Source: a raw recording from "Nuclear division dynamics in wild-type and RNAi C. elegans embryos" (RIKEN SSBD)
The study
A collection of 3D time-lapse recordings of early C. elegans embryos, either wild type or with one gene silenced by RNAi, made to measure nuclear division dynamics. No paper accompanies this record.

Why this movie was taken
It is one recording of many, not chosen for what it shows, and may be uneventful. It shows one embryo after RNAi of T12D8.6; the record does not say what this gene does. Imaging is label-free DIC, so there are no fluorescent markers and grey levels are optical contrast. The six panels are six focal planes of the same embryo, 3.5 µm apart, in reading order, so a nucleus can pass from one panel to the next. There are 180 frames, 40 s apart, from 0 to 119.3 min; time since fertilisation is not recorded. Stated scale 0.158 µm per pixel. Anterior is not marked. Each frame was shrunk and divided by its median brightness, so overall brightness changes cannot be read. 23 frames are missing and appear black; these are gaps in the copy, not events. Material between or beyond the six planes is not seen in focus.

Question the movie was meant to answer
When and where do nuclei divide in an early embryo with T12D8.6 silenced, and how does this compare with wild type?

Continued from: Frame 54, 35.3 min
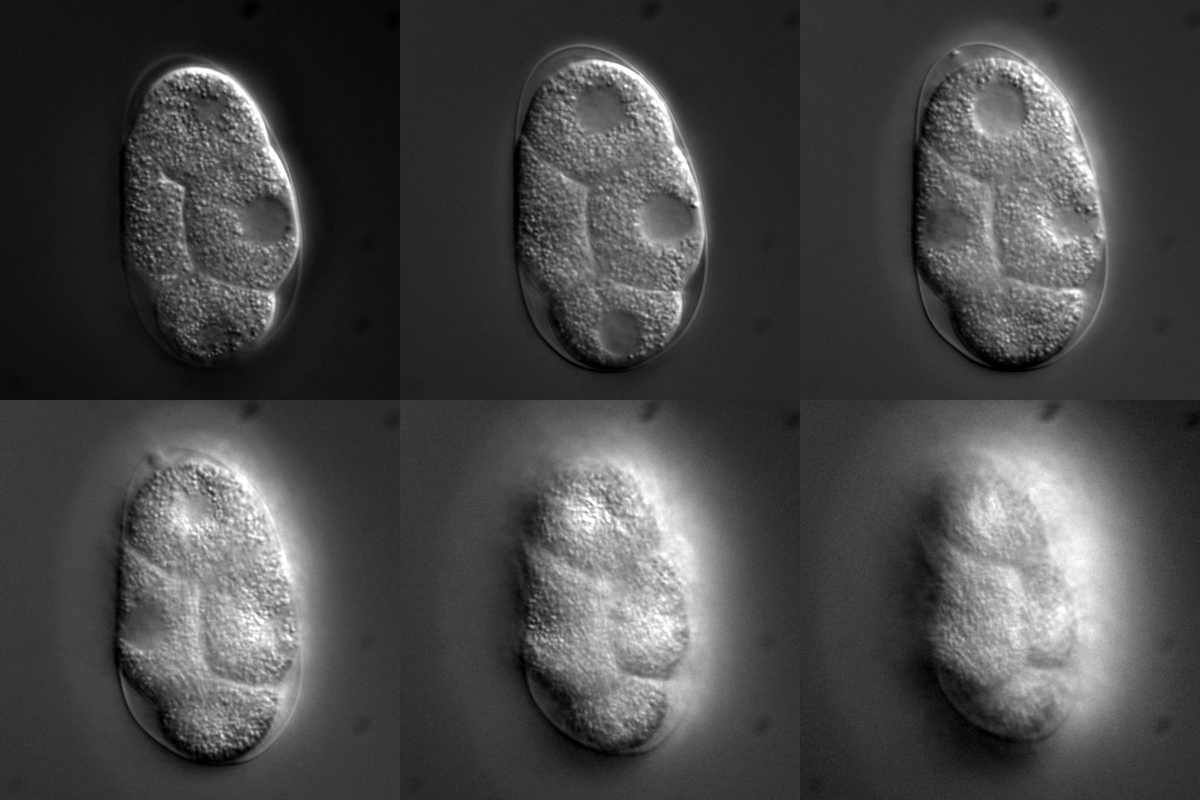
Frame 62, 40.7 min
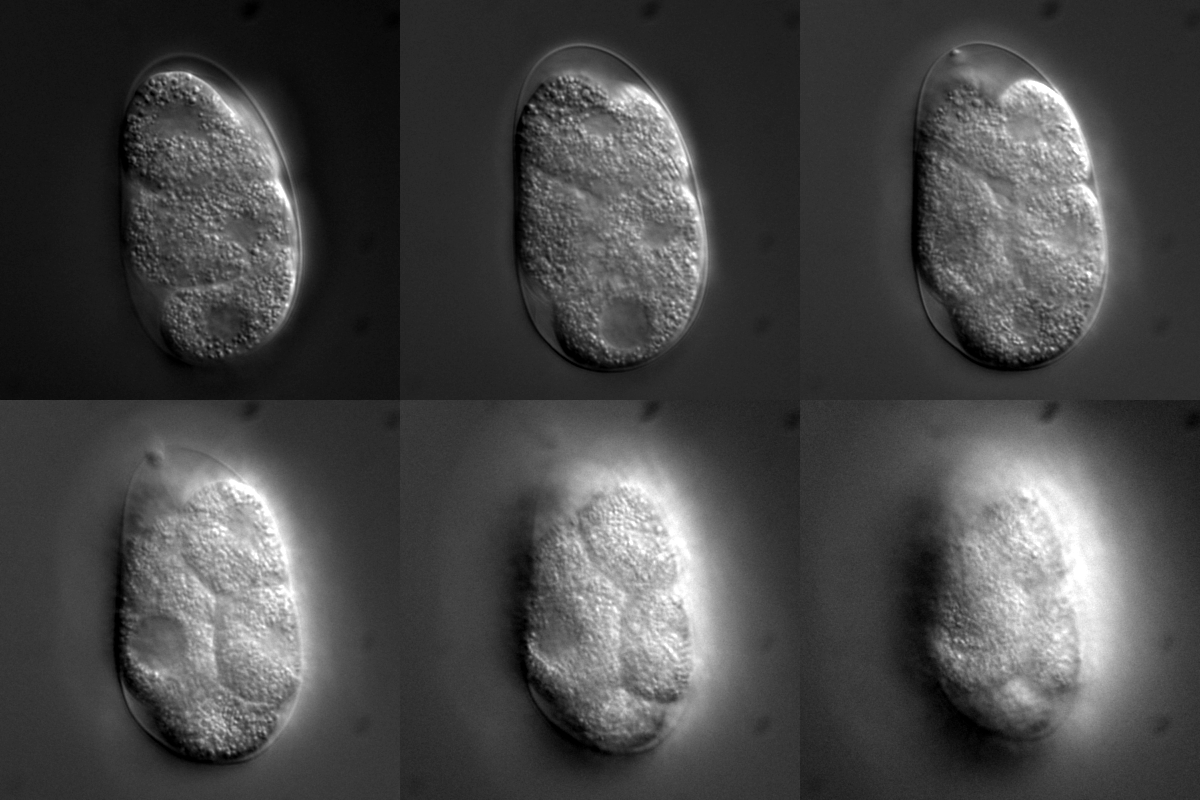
ABa and ABp enter mitosis almost together and are dividing by 40.7 min, while EMS and P2 lag with intact nuclei. The AB-lineage nuclei shrink and lose their crisp discs from about 37.3–38.7 min, consistent with chromosome condensation and approaching envelope breakdown. That is about 14 min after AB did the same, close to a wild-type cycle.

By 40.7 min ABa has split into two lobes at different depths, with a deep anterior notch between them. ABp also extends from the first planes to the deeper ones, so both spindles probably had a large component through the depth of the embryo, as expected for the normal left–right AB divisions. Rounding pulls the anterior cortex off the shell, and furrowing again argues for working actomyosin. Complete cytokinesis is not yet shown.

One ABp half now spreads across the first plane where EMS lay, and EMS's nucleus moves roughly two planes deeper, probably displaced by its dividing neighbour. The lag fits the normal order: AB daughters, EMS, then P2.

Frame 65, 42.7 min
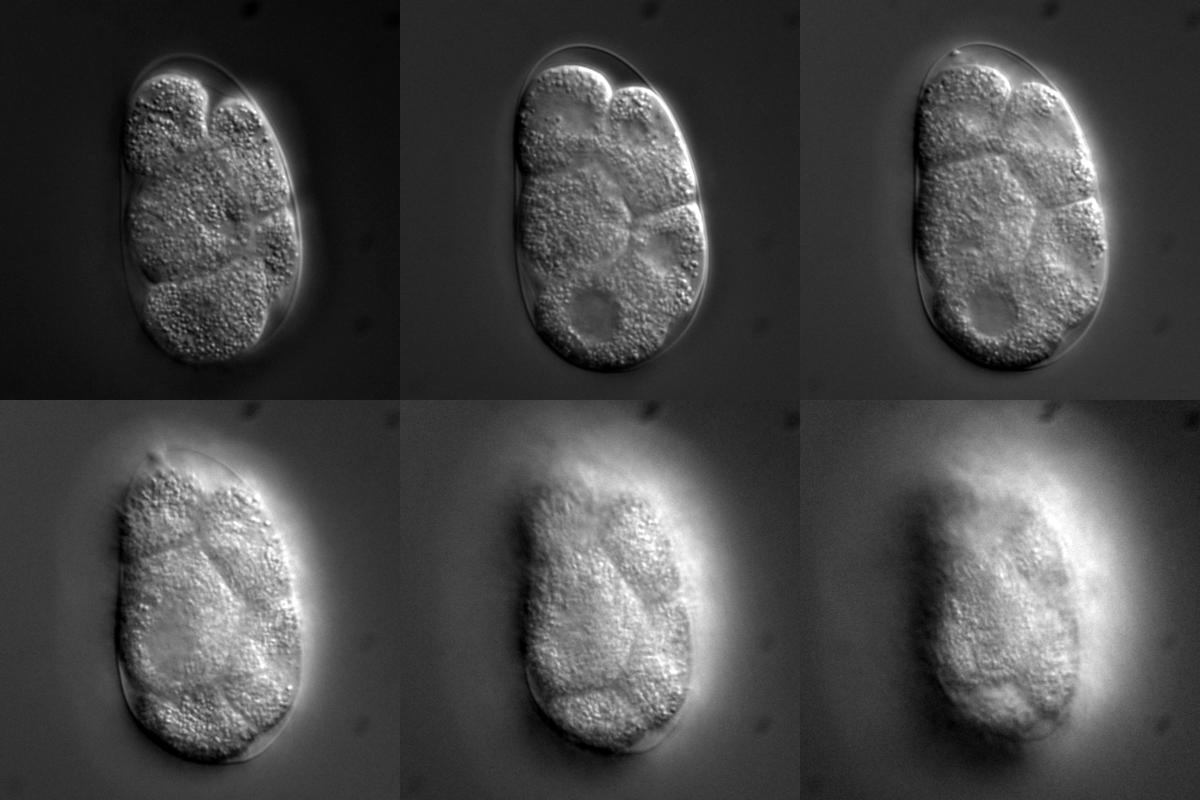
EMS has entered mitosis and P2 remains in interphase, keeping the normal order of AB daughters, then EMS, then P2. EMS's nucleus is still present at 41.3 min. By 42.7 min its disc has given way to a diffuse granule-poor zone, consistent with envelope breakdown and early spindle assembly about 2–3 min after the AB daughters lost their nuclei; the spindle axis is not resolved. EMS also rounds up and regains the second and third planes, probably because rising cortical tension pushes ABp's daughters dorsally.

The ABa daughters separate further: their cleft deepens and appears in nearer planes, while smooth patches within them probably mark re-forming nuclei. Their lobes are skewed, the first-plane one lying more anterior. If that plane faces the viewer, the axes make it the left daughter, matching wild-type chirality. In wild type, chiral actomyosin flows turn ABa and ABp by about 20° during cytokinesis and so break left–right symmetry (PMC7394549).

P2's intact nucleus shifts ventrally, perhaps in preparation for its division or simply as P2 is reshaped by its neighbours.

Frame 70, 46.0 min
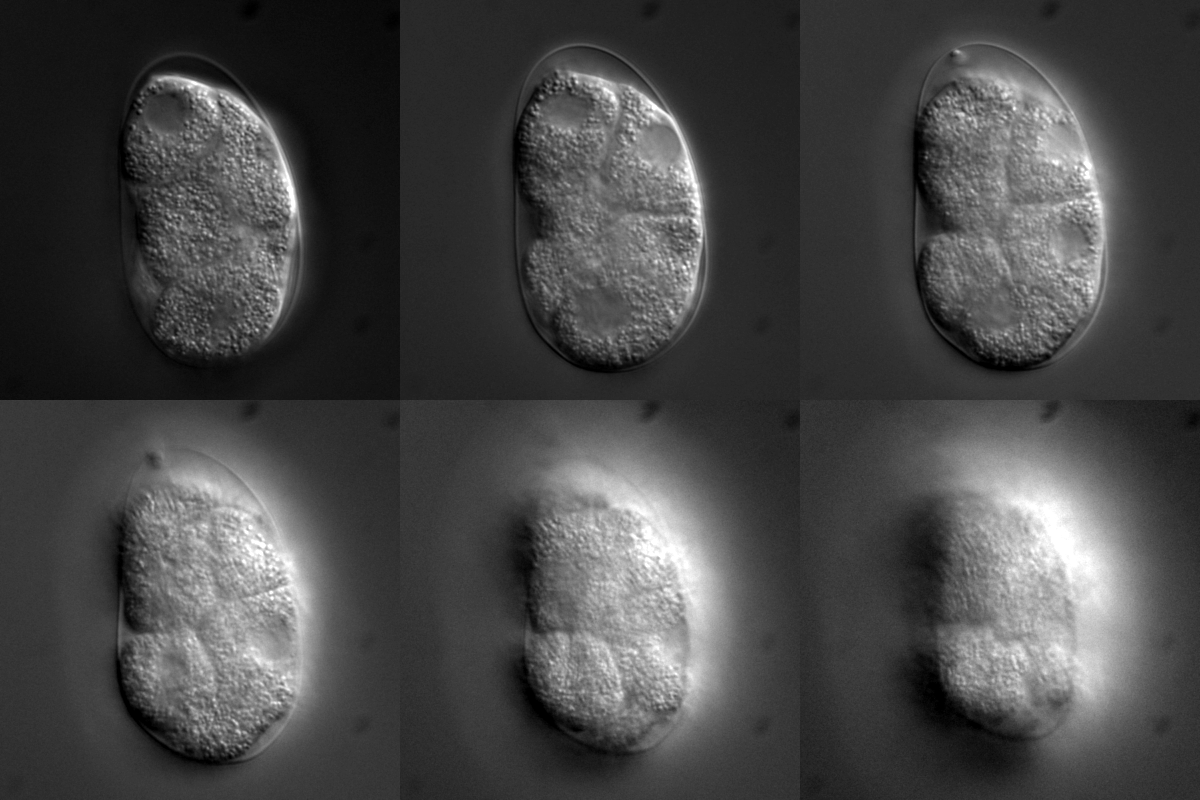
EMS has divided along the embryo's long axis into an anterior MS and a posterior E, while P2 is only now entering mitosis. EMS stretches lengthwise by 44.0 min, its ventral flank dents at 44.7 min, and by 46.0 min a cleft crosses the middle and deeper planes, separating E near P2. In wild type, Wnt and MES-1/SRC-1 signals from P2 align this spindle and help specify E as endoderm; the axis fits that signalling, but fate cannot be read here. Furrowing again shows working actomyosin, although complete closure is not proven.

P2's nucleus stays crisp to 44.7 min, then fades and becomes ragged by 46.0 min, probably from chromosome condensation and approaching envelope breakdown. That lag of about 3–4 min behind EMS keeps the wild-type order.

The ABa daughters' nuclei swell into clear discs at different depths, and a nucleus is visible in a dorsal ABp daughter. The relaxing ABa daughters flatten together, closing their anterior notch, probably as mitotic cortical tension falls.

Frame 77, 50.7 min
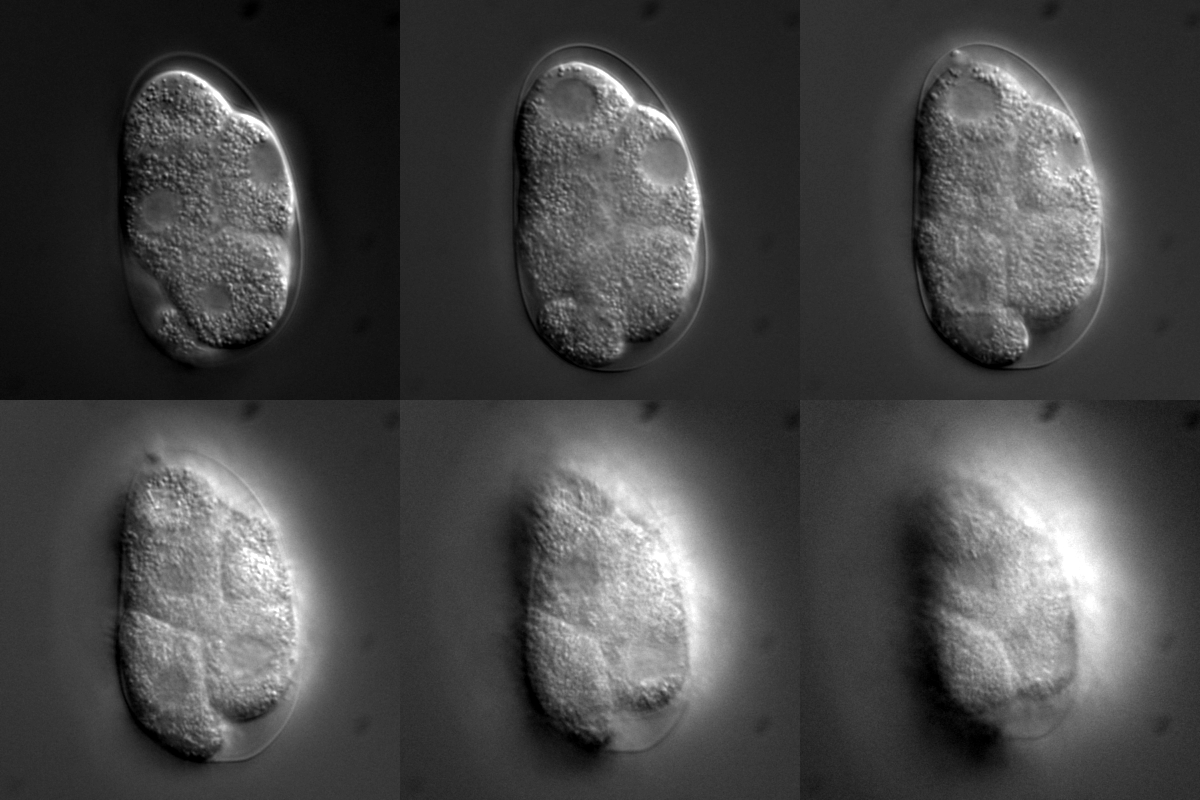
P2 completes the third round of divisions, bringing the embryo to the eight-cell arrangement. P2's nucleus is lost by about 47.3 min. By 49.3 min a small granular cell stands out at the posterior-ventral end beside E, while a larger sister lies dorsally in the nearer planes: probably the germline P3 and somatic C. This follows EMS by about 3 min, as in wild type. In wild type, P2 reverses its PAR polarity, placing P3 toward E; the arrangement here fits that, although polarity itself is not visible. Closure of the furrow is not proven.

Nuclei are re-forming: C's is distinct by 50.7 min, P3's only faint, and E's enlarges in the middle planes, while MS is harder to resolve. AB-lineage nuclei remain large and crisp, so their next mitosis has not visibly begun.

The anterior notch between AB cells nevertheless reopens, and the anteriormost cell advances toward the shell as its nucleus shifts deeper. This probably reflects neighbour rearrangement and cortical tension, and shows that the earlier flattening was temporary.

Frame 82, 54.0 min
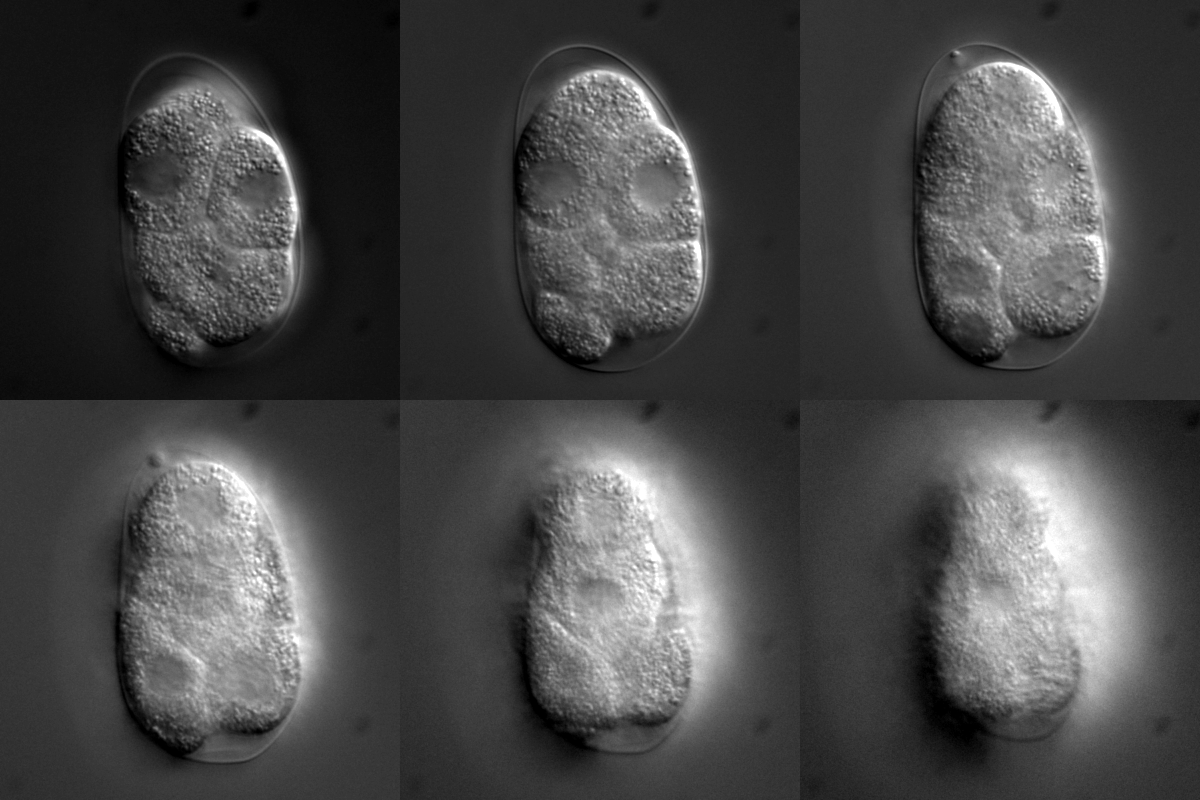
The eight-cell embryo is repacking during interphase, and its AB-lineage cells are now nearing their next mitosis. The anteriormost cell's nucleus sinks from the second and third planes to the fourth and fifth. Its ventral neighbour swings forward and carries its nucleus anteriorly, and the nearest anterior cortex draws back from the shell. Meanwhile a large nucleus in the posterior-dorsal region comes up into the third plane. These opposing depth shifts could come from a partial roll about the long axis, but unequal cortical tension and adhesion are probably reshaping contacts too.

The two AB-like nuclei in the nearest planes are crisp until about 52.7 min and have softer, more ragged outlines by 54.0 min, probably from chromosome condensation. That is roughly 16 min after their parents looked similar.

The P1 descendants lag, as expected. E's nucleus remains large and intact, a deep central nucleus sharpens in the cell that should be MS, and P3's becomes clear in the third plane. C's small nucleus leaves the nearest plane while its cell stays beside P3, so it has probably moved out of the imaged depth rather than entered mitosis.

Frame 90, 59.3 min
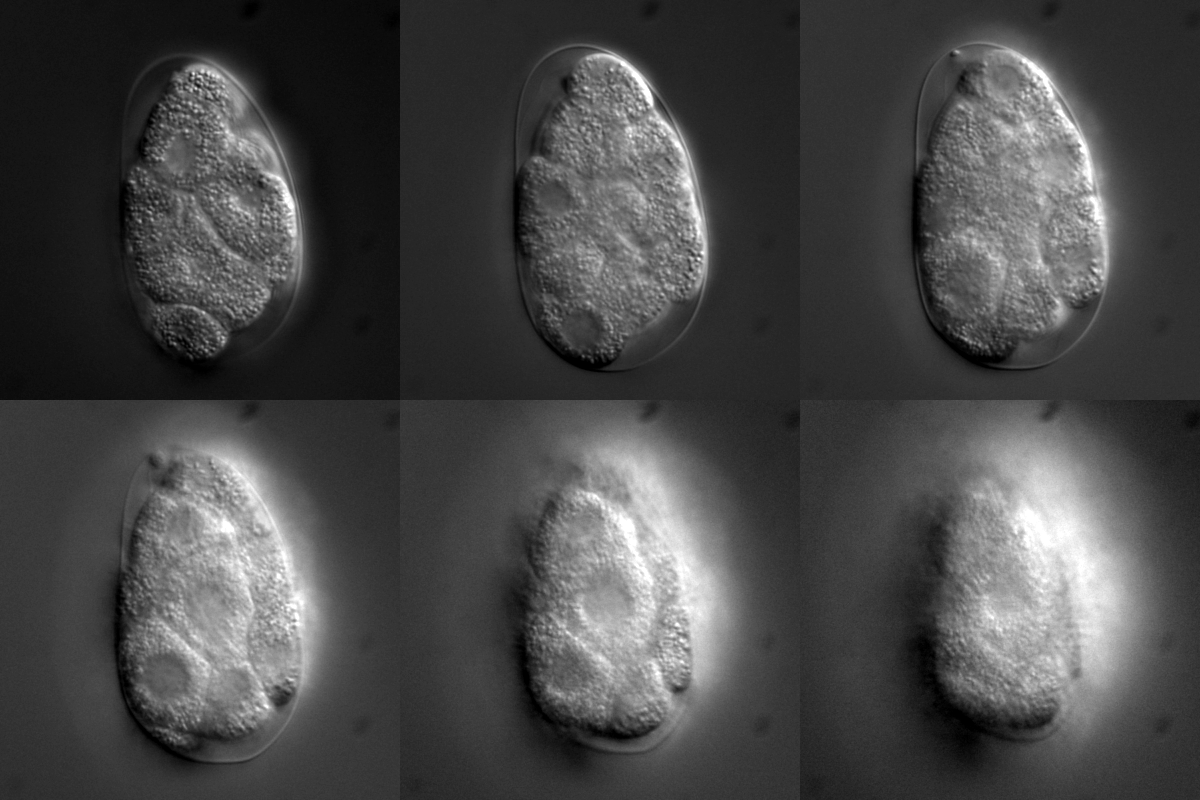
The AB-lineage cells complete another synchronous mitosis while the P1 descendants visible here stay in interphase, probably bringing the embryo to about twelve cells. The two crisp nuclei in the nearest planes fade after 54.7 min and are gone by 56.0 min, consistent with envelope breakdown. New boundaries cut across this region by 56.7 min, and an anterior cleft shows in the deeper planes by 57.3 min. That is about 16 min after the previous AB furrows, near a wild-type cycle. The large posterior-dorsal nucleus is also lost and smaller cells replace it, so it was probably in an ABp daughter.

By 59.3 min smaller nuclei have re-formed, including one at the anterior pole, where a daughter has pushed toward the shell. Repeated furrowing again shows working actomyosin.

E's nucleus remains large and intact, as does a central deep one, probably MS. P3's nucleus enlarges and becomes clear in the second plane. This preserves the AB-first order, which in wild type reflects lineage-specific cell-cycle control.

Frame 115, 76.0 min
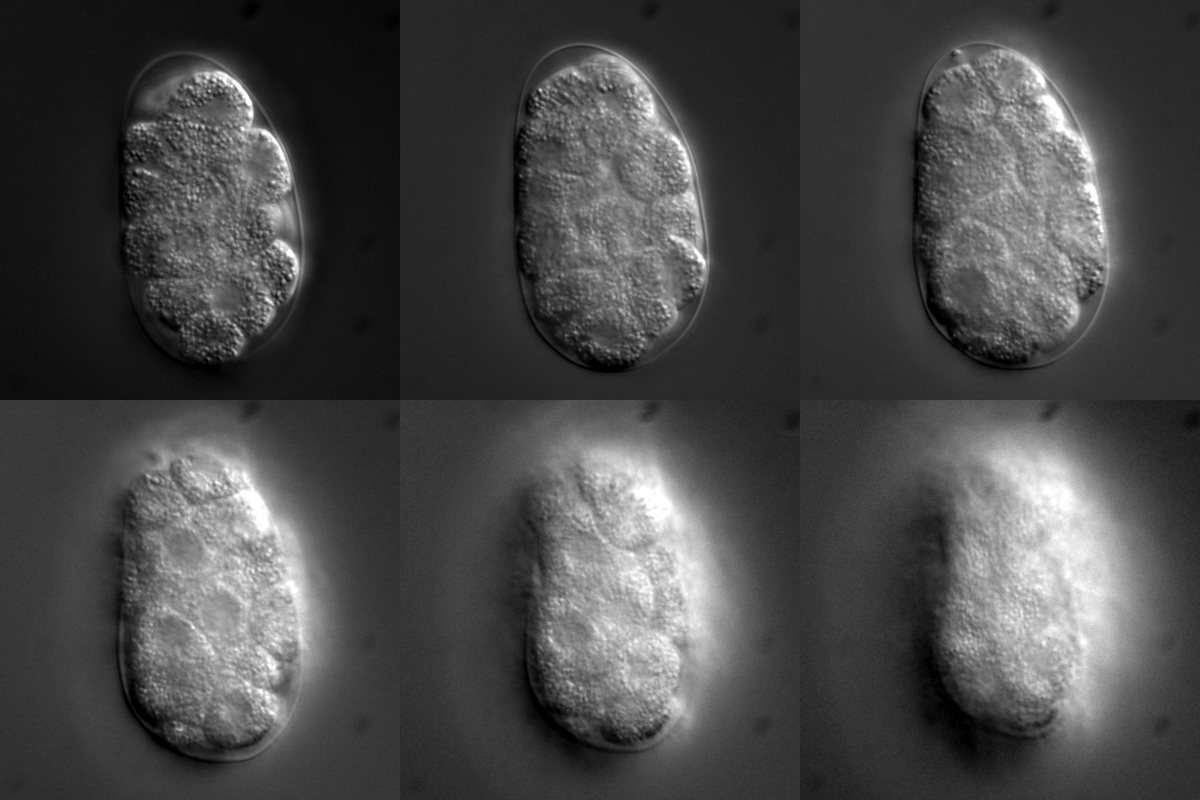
The P1 descendants pass through a staggered round of division, and the AB lineage then divides again. MS goes first: its deep central nucleus is lost by about 62 min, and a cleft cuts across mid-embryo by 64 min. E's nucleus holds until about 64 min, and its cell then divides by about 67 min, with smaller nuclei re-formed by 68.0 min. MS thus divides roughly 18–19 min after EMS, and E follows about 3 min later.

C, beside P3 in the nearest plane, has a crisp nucleus at 64.6 min, a long spindle-like clear zone by 68.0 min and a furrow by 70.0 min, about 21 min after C was born.

AB-lineage nuclei swell until 73.3 min and are lost almost together between 74.0 and 76.0 min, as the cortex becomes scalloped with rounded cells. This comes about 19 min after their last envelope breakdown, a modest lengthening expected in wild type. Large deep nuclei, probably of the MS and E daughters, stay intact, so lineage timing persists.

P3's nucleus becomes ragged by 74.0 min. By 76.0 min the near posterior cell has shrunk from about 13–14 to 9–10 µm across and a small granular cell lies deeper at the pole, so P3 has probably divided into P4 and D, about 26 min after its birth.

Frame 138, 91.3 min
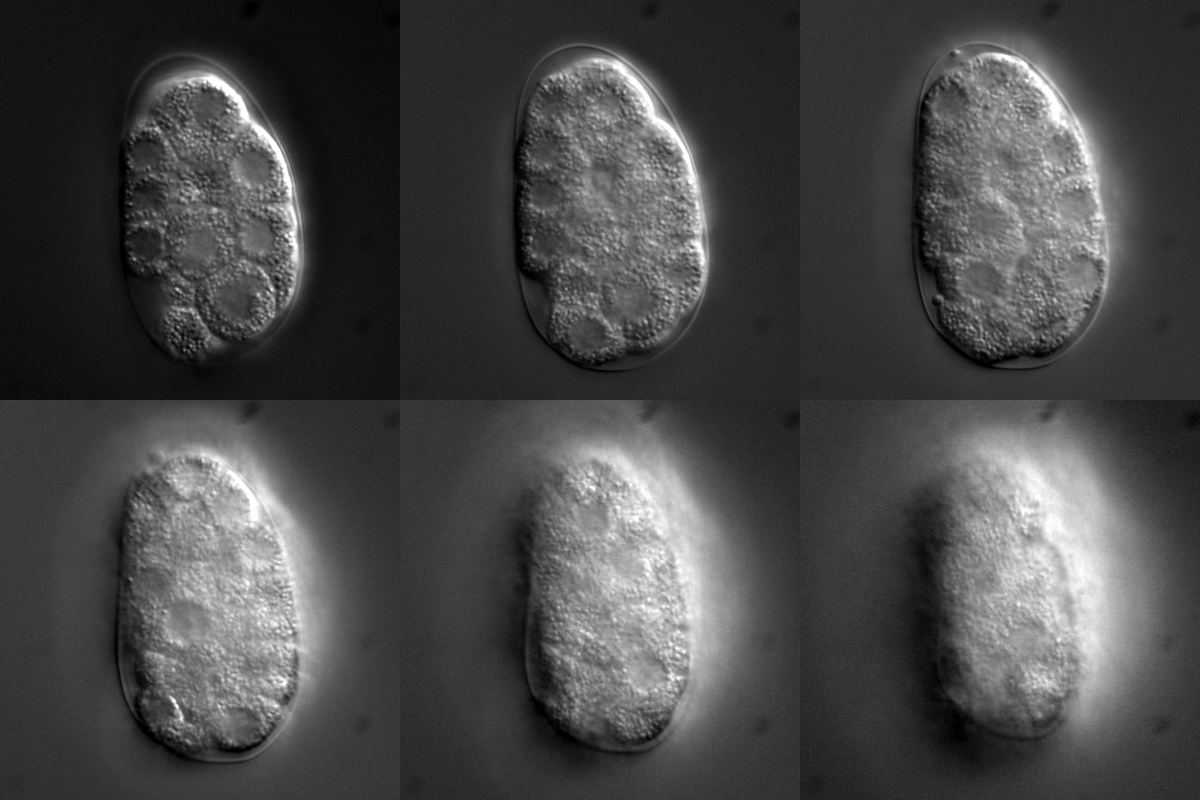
The AB lineage returns to interphase at about the 26-cell stage, while the MS daughters divide and E's two daughters probably begin to leave the ventral surface. Small AB nuclei are recognisable from about 77–80 min and swell until 91.3 min, when at least seven smooth discs fill the nearest plane, fitting nuclear import and DNA replication. No new AB round is visible about 17 min after envelope breakdown, as expected while cycles lengthen.

Two deep nuclei, probably of the MS daughters, are lost between about 84 and 88 min, some 23 min after MS's own. E's daughters instead keep large intact nuclei. In wild type, MS daughters take 22–24 min and E daughters, slowed by WEE-1.1, 40–42 min (PMC4152275).

The E daughters' nuclei start about 8.5–9 µm from the ventral shell. The anterior one lies about 12 µm inside by 91–92 min, and the posterior one has moved only 1–2 µm. Wild-type gastrulation begins at 26 cells, when these two cells internalise with NMY-2 accumulating apically (PMC3583717), so this is probably its onset, although the apical surfaces are not resolved.

At the posterior end, the small granular cell is probably a P3 daughter. The rounder neighbour is a C daughter, since its nucleus can be followed from C's division.

